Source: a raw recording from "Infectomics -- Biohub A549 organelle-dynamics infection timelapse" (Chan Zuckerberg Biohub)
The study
Live A549 human lung adenocarcinoma cells carrying fluorescent reporters are filmed over time on Mantis, a combined label-free and light-sheet microscope. With this marker the archive holds 45 dengue fields (MOI 5, five wells) and 9 uninfected fields (one well). Fields of one well can overlap, so they are not independent replicates.

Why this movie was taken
It is one dengue field of that collection, made to follow organelles during infection; it was not chosen for what it shows and may be uneventful. Left panel: fluorescence, green = SEC61B (endoplasmic reticulum), magenta = pAL40 (viral infection reporter). From general knowledge, not the record, sensors of this kind are anchored in the endoplasmic reticulum and move into the nucleus once cut by the viral protease. Right panel: label-free phase of the same field, one plane. 67 frames, 30 min apart, from 3 to 36 h after infection (taking the archive's hours post perturbation as the first frame); 0.227 µm per pixel. Fluorescence is a projection that may not span the cells' whole depth, with fixed contrast and gamma 0.7; the brightest parts can saturate. Bleaching, drift and focus are uncorrected.

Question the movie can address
Do the distribution and brightness of the two markers, and the cells' shape, number and survival, change over this period, and if so when and in which cells?

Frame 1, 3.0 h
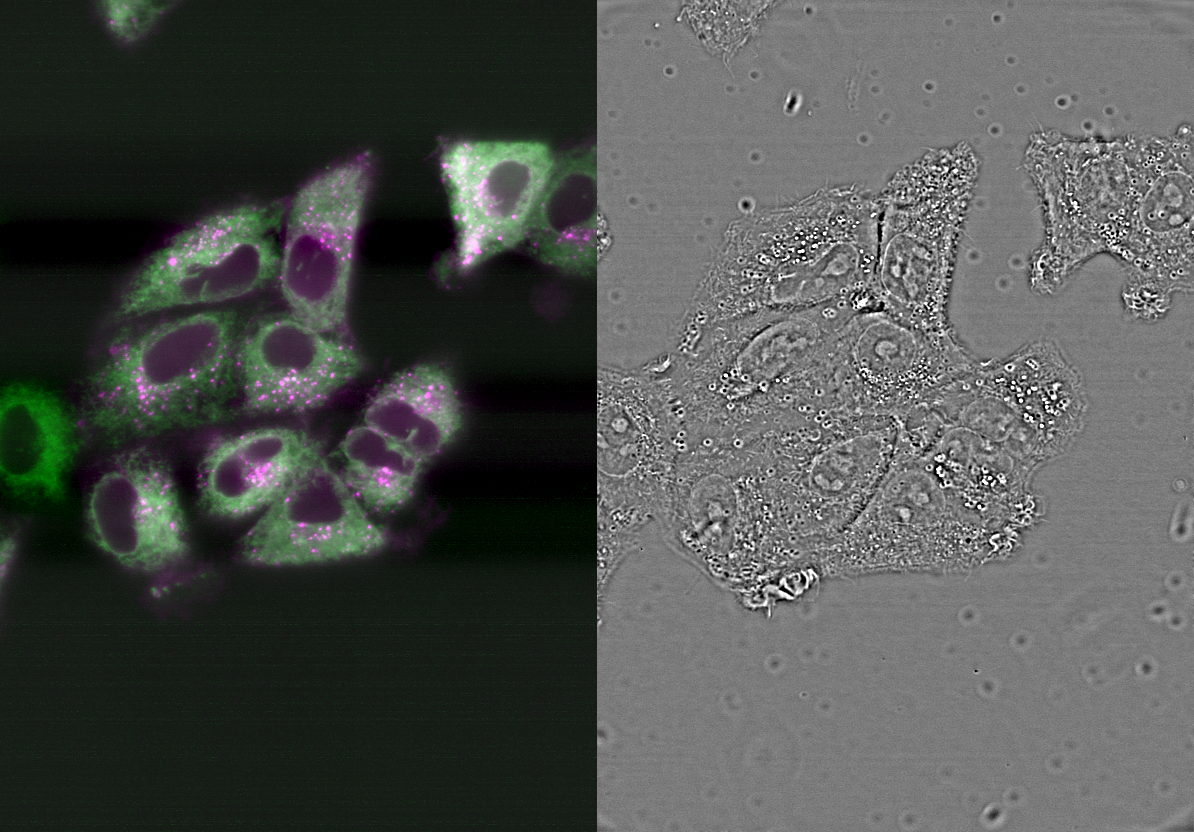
These A549 lung epithelial cells carry SEC61B, a subunit of the translocon through which new proteins enter the endoplasmic reticulum, so it outlines the ER network and the nuclear envelope continuous with it. Dengue depends on that membrane: in other work, its RNA is translated into one polyprotein there, the viral NS2B-NS3 protease helps cut it, and the ER is remodelled into replication compartments. If pAL40 is a typical ER-anchored sensor, protease activity should release it into the nucleus, so the movie tests when each cell crosses that threshold and what then happens to its ER and survival.

At 3 h the cells look healthy and no nucleus is clearly switched on. They lie flat in a cohesive island with a few neighbours, with intact nuclei, nucleoli and many vesicles or droplets in phase. SEC61B fills the cytoplasm and rims the nuclei, several of which have envelope folds. pAL40 overlaps the ER and also forms puncta, often clustered beside the nucleus, probably sensor in lysosomes or aggregates. Its faint nuclear signal could be background or a little soluble reporter, so it is the baseline rather than proof of infection. Expression varies: a cell at the left edge has SEC61B but almost no pAL40, so it could be infected without reporting it.

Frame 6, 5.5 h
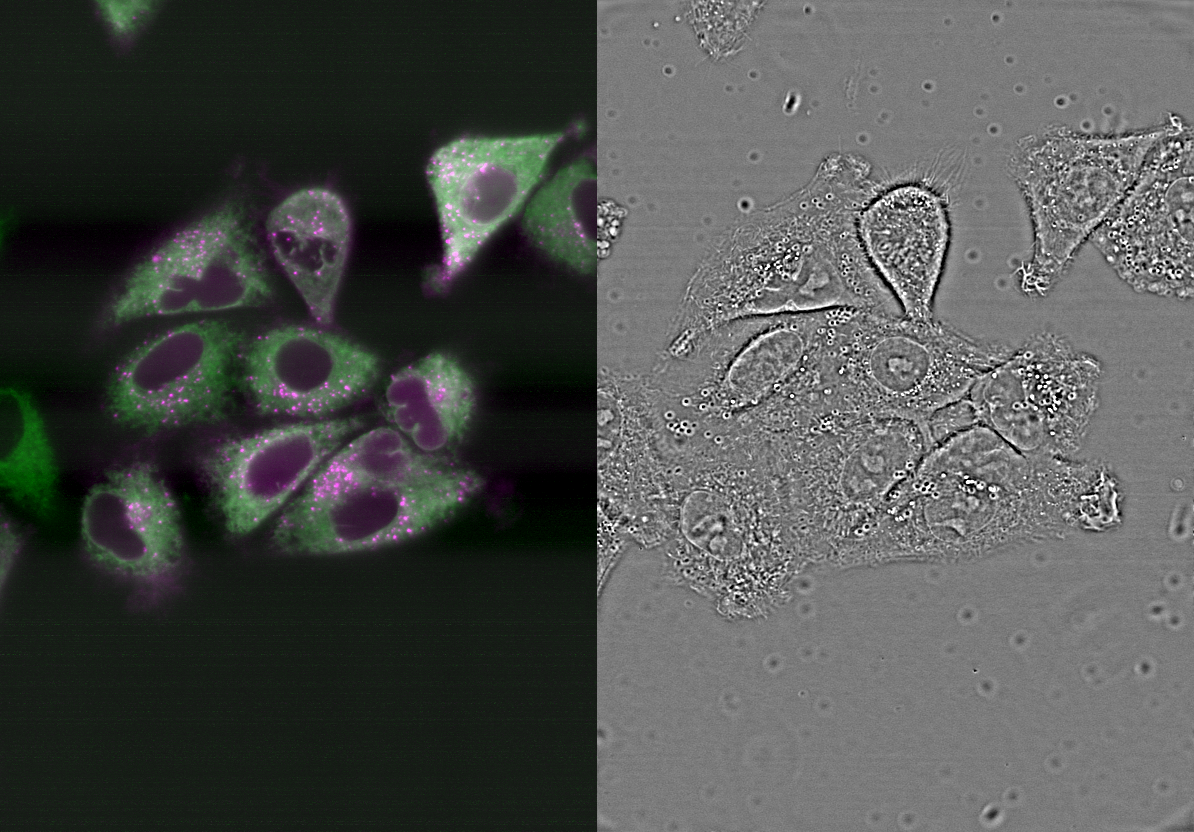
The cell at the top of the island is probably entering mitosis. Its nucleus swelled and kept a smooth SEC61B rim until 5.0 h. By 5.5 h the cell has pulled in to a teardrop, leaving thin retraction fibres, and the rim has given way to irregular SEC61B-poor patches. Condensed chromosomes excluding ER after envelope breakdown would look like this, as the dispersed envelope merges into the ER. Early death could also round and distort it, so a division or lack of one will decide. With its envelope open, its nuclear pAL40 cannot be read as protease activity.

The other cells stay spread and keep migrating. At the island's right side, a cell with a folded nucleus has separated from its former partner and now crowds against, or overlaps, the cell below. Their pAL40 remains punctate and ER-like with no sustained nuclear rise, which fits little viral protease this early but does not show that they are uninfected.

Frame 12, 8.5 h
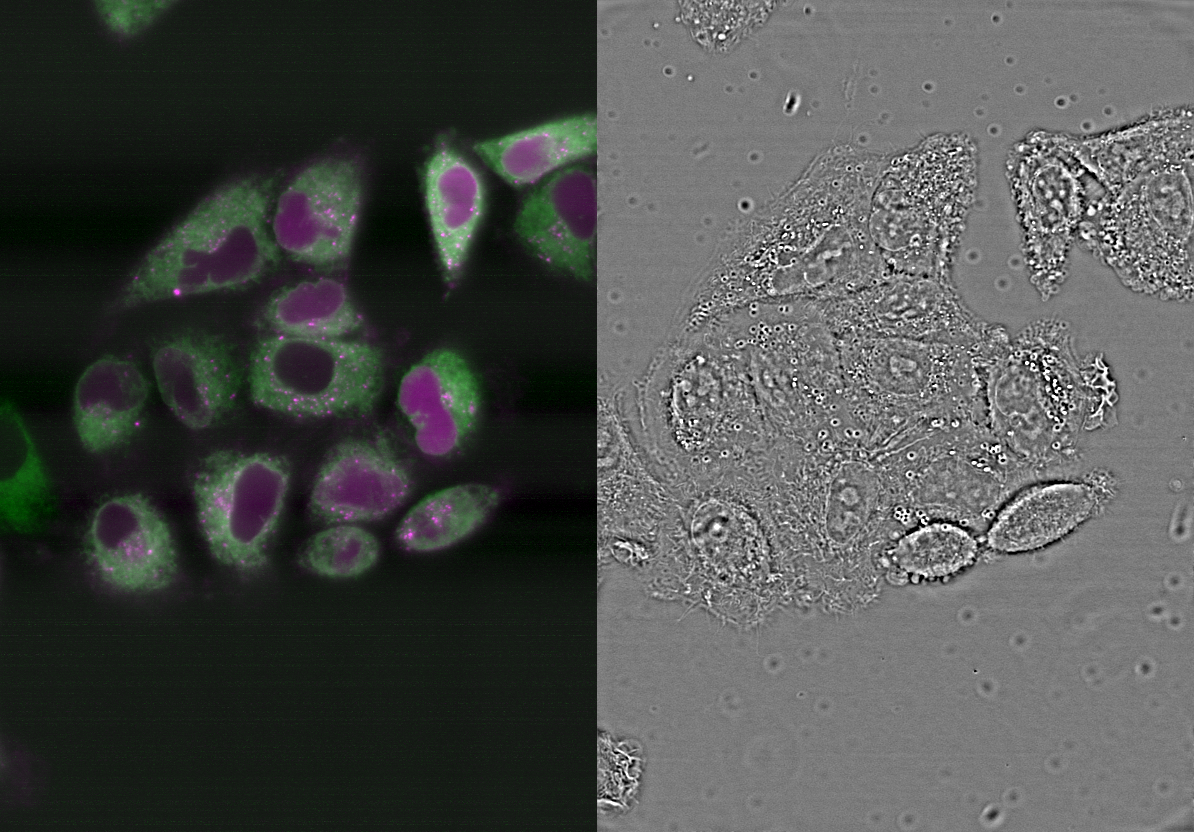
The folded-nucleus cell at the island's right side is the first convincing candidate for reporter activation. Its nuclear pAL40 climbs steadily from about 6 h and by 8.5 h is roughly twice its 5.5 h level, while its cytoplasm loses pAL40 and keeps SEC61B. It did not divide and its envelope stays closed, so protease cleaving the ER-anchored sensor, followed by nuclear import, is the likeliest cause; in other work a dengue sensor of this design began entering nuclei about 8 h after infection (PMC9640912). The round-nucleus cell beside it dims slightly, which argues against a field-wide brightening.

The suspected mitosis was real: the top cell had split by 6.0 h. Three more cells followed: a left-side cell by 6.5 h, the bright upper-right cell by 7.0 h and the lower-right cell by 8.5 h, so infection conditions are not blocking division here. Nuclear pAL40 rises in the top and upper-right daughters, but the left pair's nuclei stay dim. Mitosis alone therefore need not fill nuclei, and cells dividing in the uninfected well also re-form dark ones, although a little trapped reporter could contribute here. Puncta also thin out in several cells, perhaps through sensor turnover or bleaching. No cell visibly dies.

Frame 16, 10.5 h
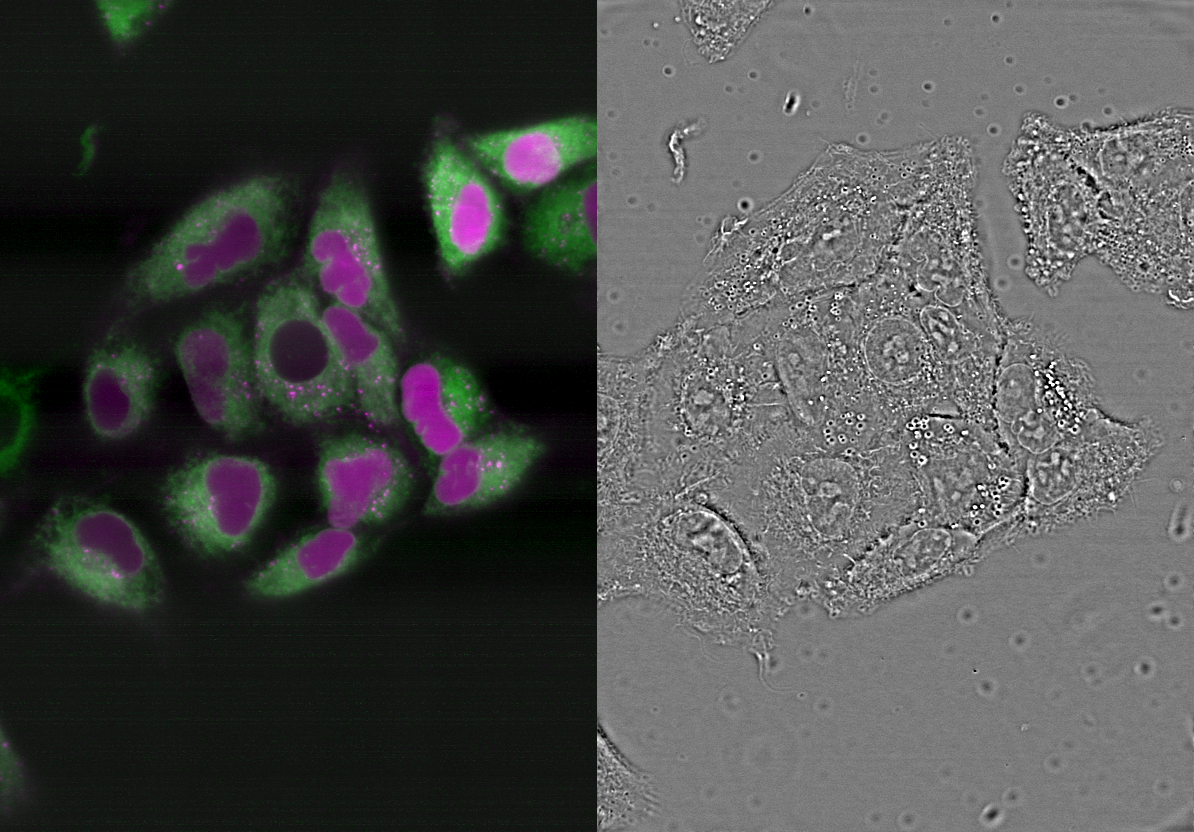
Reporter activation is probably spreading: nuclear pAL40 rises in several cells, each at its own pace, as expected if viral protease crosses the detection threshold at different times. The two upper-right daughters climb most, while their cytoplasm loses pAL40 relative to SEC61B. They divided by 7.0 h, so reporter trapped as the envelope re-formed would not explain a rise still under way at 10.5 h; continuing cleavage and import fits better. The irregular-nucleus cell below the folded-nucleus cell also brightens without dividing.

The lower-right daughters rebuild interphase nuclei by 9.5 h, then flatten and spread, first joined by a thin bridge. Their nuclei gain pAL40, but so soon after mitosis this is weaker evidence of protease activity.

The round-nucleus cell stays dark despite many pAL40 puncta, so it has the reporter but little sign of cleavage. SEC61B shows no obvious ER collapse, and no cell visibly dies: if this is infection, it is not yet grossly damaging its hosts.

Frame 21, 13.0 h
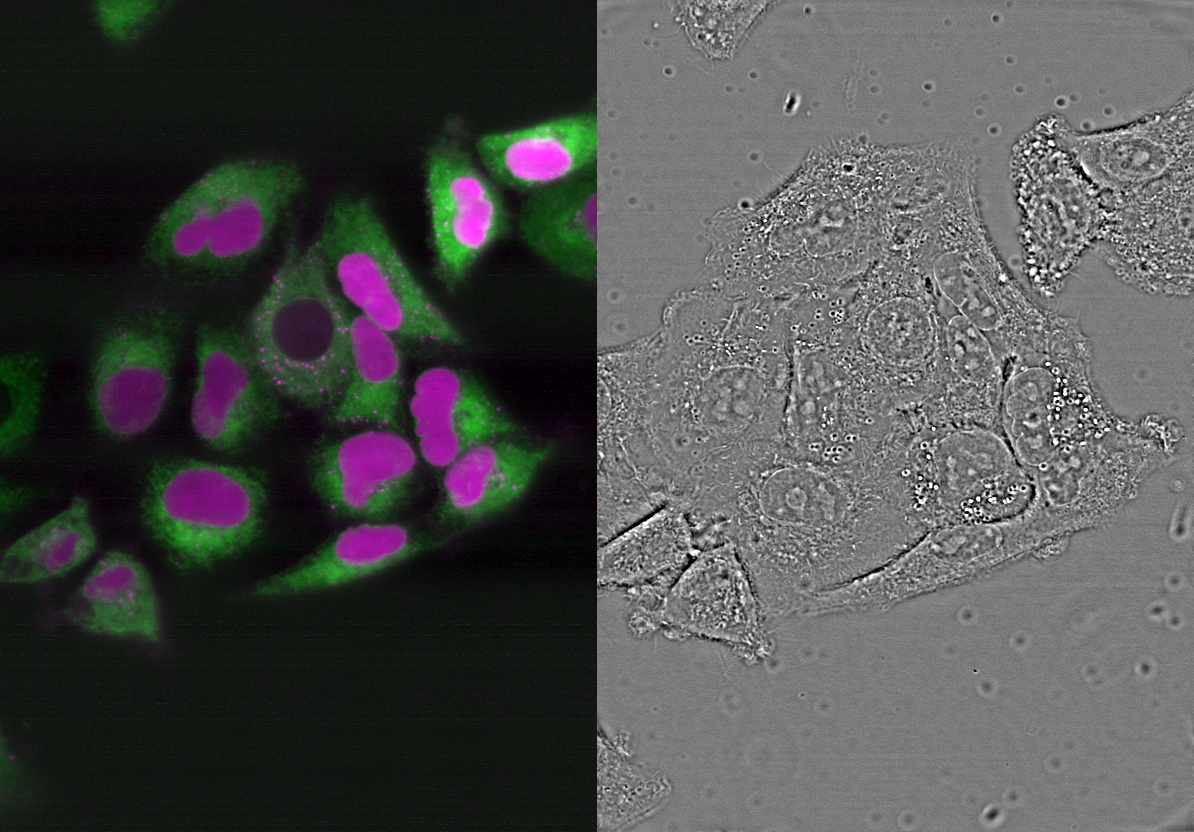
Most of the island has probably now crossed the protease detection threshold. Nuclear pAL40 climbs gradually in nearly every cell while their cytoplasm loses pAL40 relative to SEC61B, including left-side cells that were dim earlier. This reciprocal shift in undivided interphase cells favours cleavage and import over a general rise in expression. The round-nucleus cell still keeps ER-like and punctate pAL40 around a dark nucleus, so it is uninfected, delayed or poorly cleaving.

The lower-left cell shows that reporter activation does not bar mitosis. Its nuclear pAL40 rises until 12.0 h; by 12.5 h it rounds on retraction fibres and the reporter disperses, and by 13.0 h two daughters hold pAL40 in small nuclei. Such quick return suggests a soluble product re-imported as envelopes close, though chromatin association could contribute.

At the right edge, SEC61B is dense beside an indented nucleus, possibly ER remodelling or simple crowding. No cell visibly dies.

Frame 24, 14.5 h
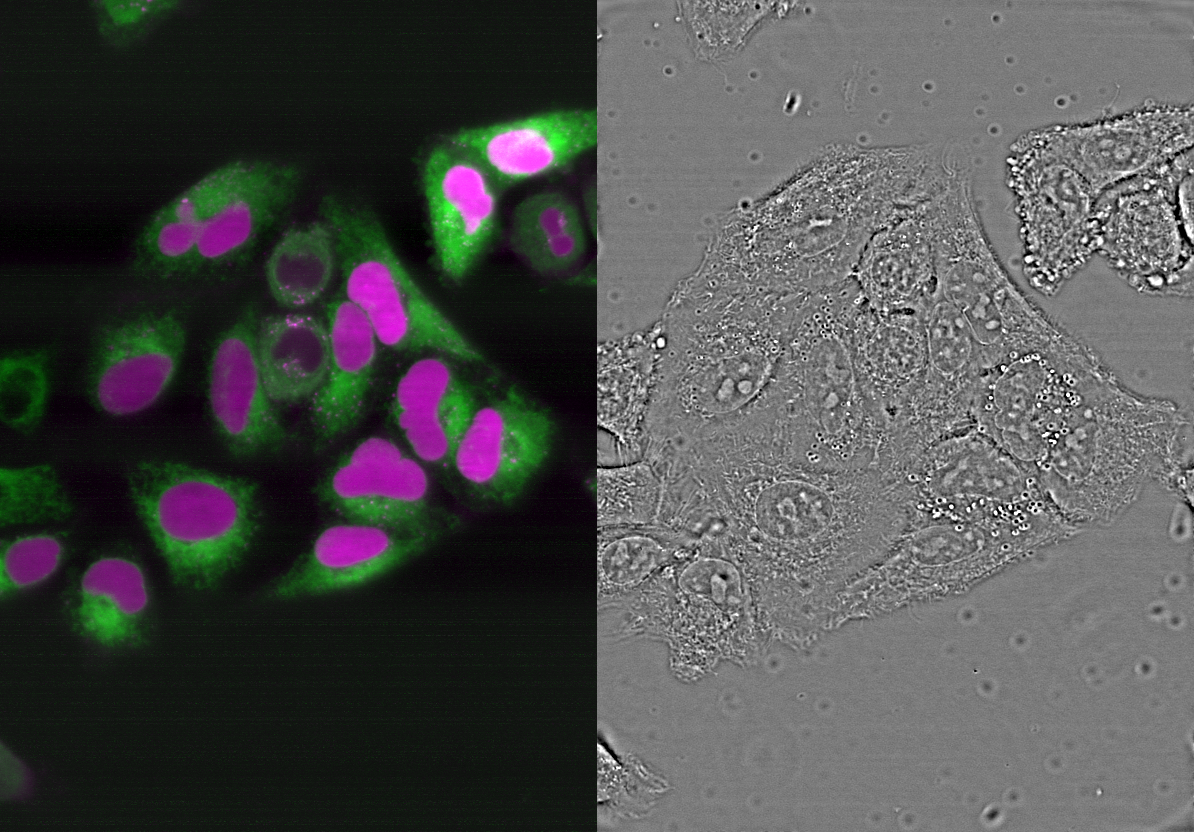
The round-nucleus cell now separates envelope breakdown from reporter activation: it divides with most of its sensor apparently uncut. It rounds on retraction fibres by 13.5 h around an ER-free chromosome zone, splits by 14.0 h, and by 14.5 h both daughters are re-spreading with SEC61B-rimmed nuclei only slightly brighter than their mother's. Its pAL40 stays ER-like and punctate and passes to both daughters. Envelope breakdown therefore does not by itself fill nuclei, probably because uncut sensor remains on membrane; cells dividing in the uninfected well likewise re-form dark nuclei. The lower-left daughters differ: pAL40 keeps concentrating in their expanding nuclei, consistent with inheriting soluble, already cut reporter. The new dim pair may be uninfected, delayed or poorly cleaving.

The left-edge cell that carries SEC61B but almost no pAL40 also rounds by 13.5 h, lacks a clear nuclear rim at 14.0 h and shows one again by 14.5 h, so it probably divides too. The right-edge cell rounds by 14.0 h and by 14.5 h has a small, lobed, pAL40-positive nucleus beside another rounded outline, probably a recent division; its earlier dense SEC61B need not have meant viral remodelling. The top cell's nucleus gains a small pAL40-positive bulge or fragment, cause unclear. Elsewhere nuclei stay reporter-positive, the ER keeps its layout, and no cell visibly dies.

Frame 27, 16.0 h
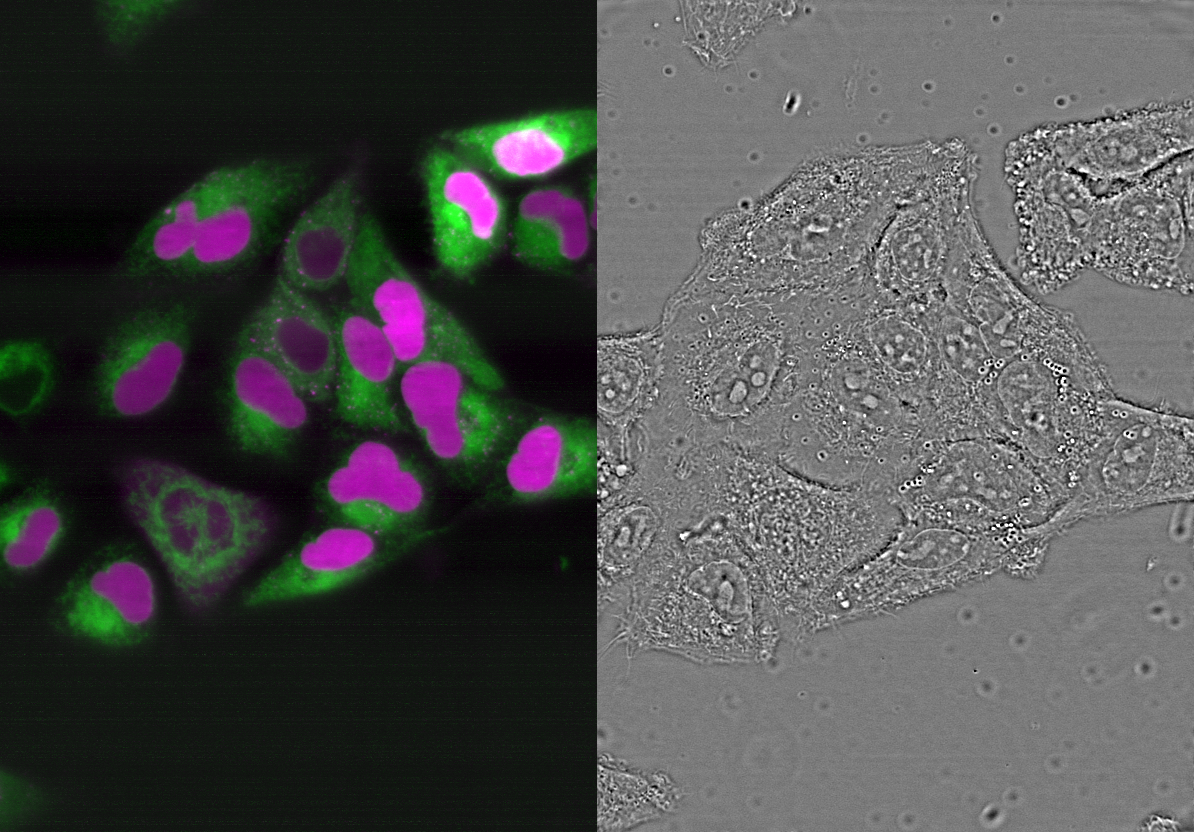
The large cell at the island's lower centre probably enters mitosis. Its round nucleus still holds pAL40 at 15.5 h, but by 16.0 h the reporter fills the cell out to its margins. SEC61B now surrounds two ER-poor zones with strands between them, and phase no longer shows a nuclear outline. Envelope breakdown would release soluble, cut reporter this abruptly, while chromosomes and spindle displace ER; the exact stage is unclear. The cell is flatter than earlier dividers, so rupture or early death remains possible until daughters appear.

The dim daughters of the round-nucleus cell finish spreading and their puncta scatter from beside the nuclei. Both nuclei remain the dimmest among reporter-carrying cells, yet pAL40 in them has edged up by roughly a fifth since 15 h while the surrounding cytoplasm fades, so cleavage may already be starting. They still show that interphase re-entry does not fill nuclei at once, but they are no longer a clean negative. The right-edge nucleus expands from small and lobed to large and pAL40-rich, supporting a recent division. The top cell's nuclear bulge persists, so it is a lasting nuclear abnormality. No cell visibly dies.

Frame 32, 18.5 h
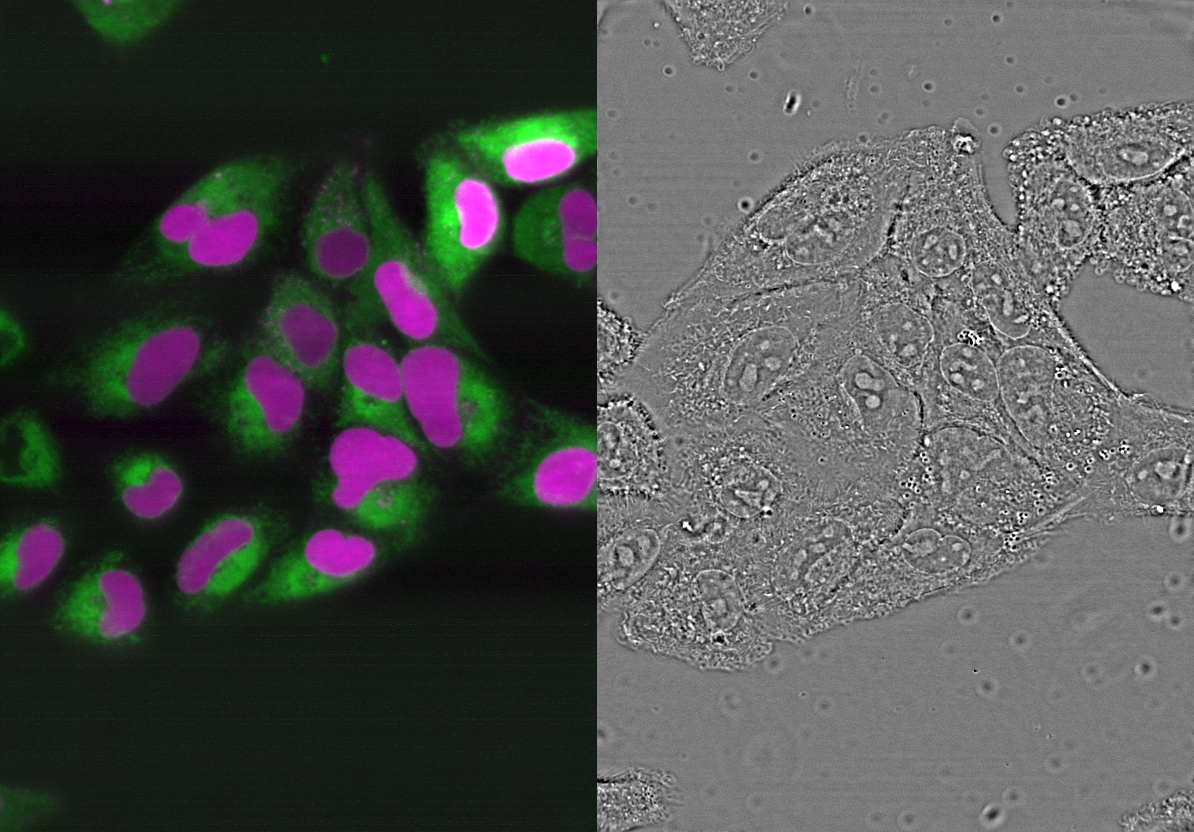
The cell at the lower centre was in mitosis, not dying. By 16.5 h it has contracted onto retraction fibres with a narrowed waist and reporter throughout. By 17.0 h two separate daughters each hold pAL40 in a closed nucleus, so already cut, soluble reporter has probably been re-imported within half an hour. Both re-spread by 18.5 h.

The round-nucleus cell's daughters now look delayed rather than negative. Their nuclear pAL40, which had edged up by 16 h, climbs faster and in step, roughly doubling between 16.0 and 18.5 h as their cytoplasm fades, though they remain the dimmest reporter-carrying nuclei and keep cytoplasmic puncta. A rise this gradual, hours after their envelopes re-formed, fits protease activity building up, perhaps from an infection inherited by both. Simple leakage or import of uncut sensor is less likely, because nuclei in the uninfected well stay dark.

In several reporter-positive cells, including the new daughters, SEC61B gathers on one side against an indented nucleus. This could be early viral ER remodelling, but post-mitotic spreading and crowding can also do it. No cell visibly dies.

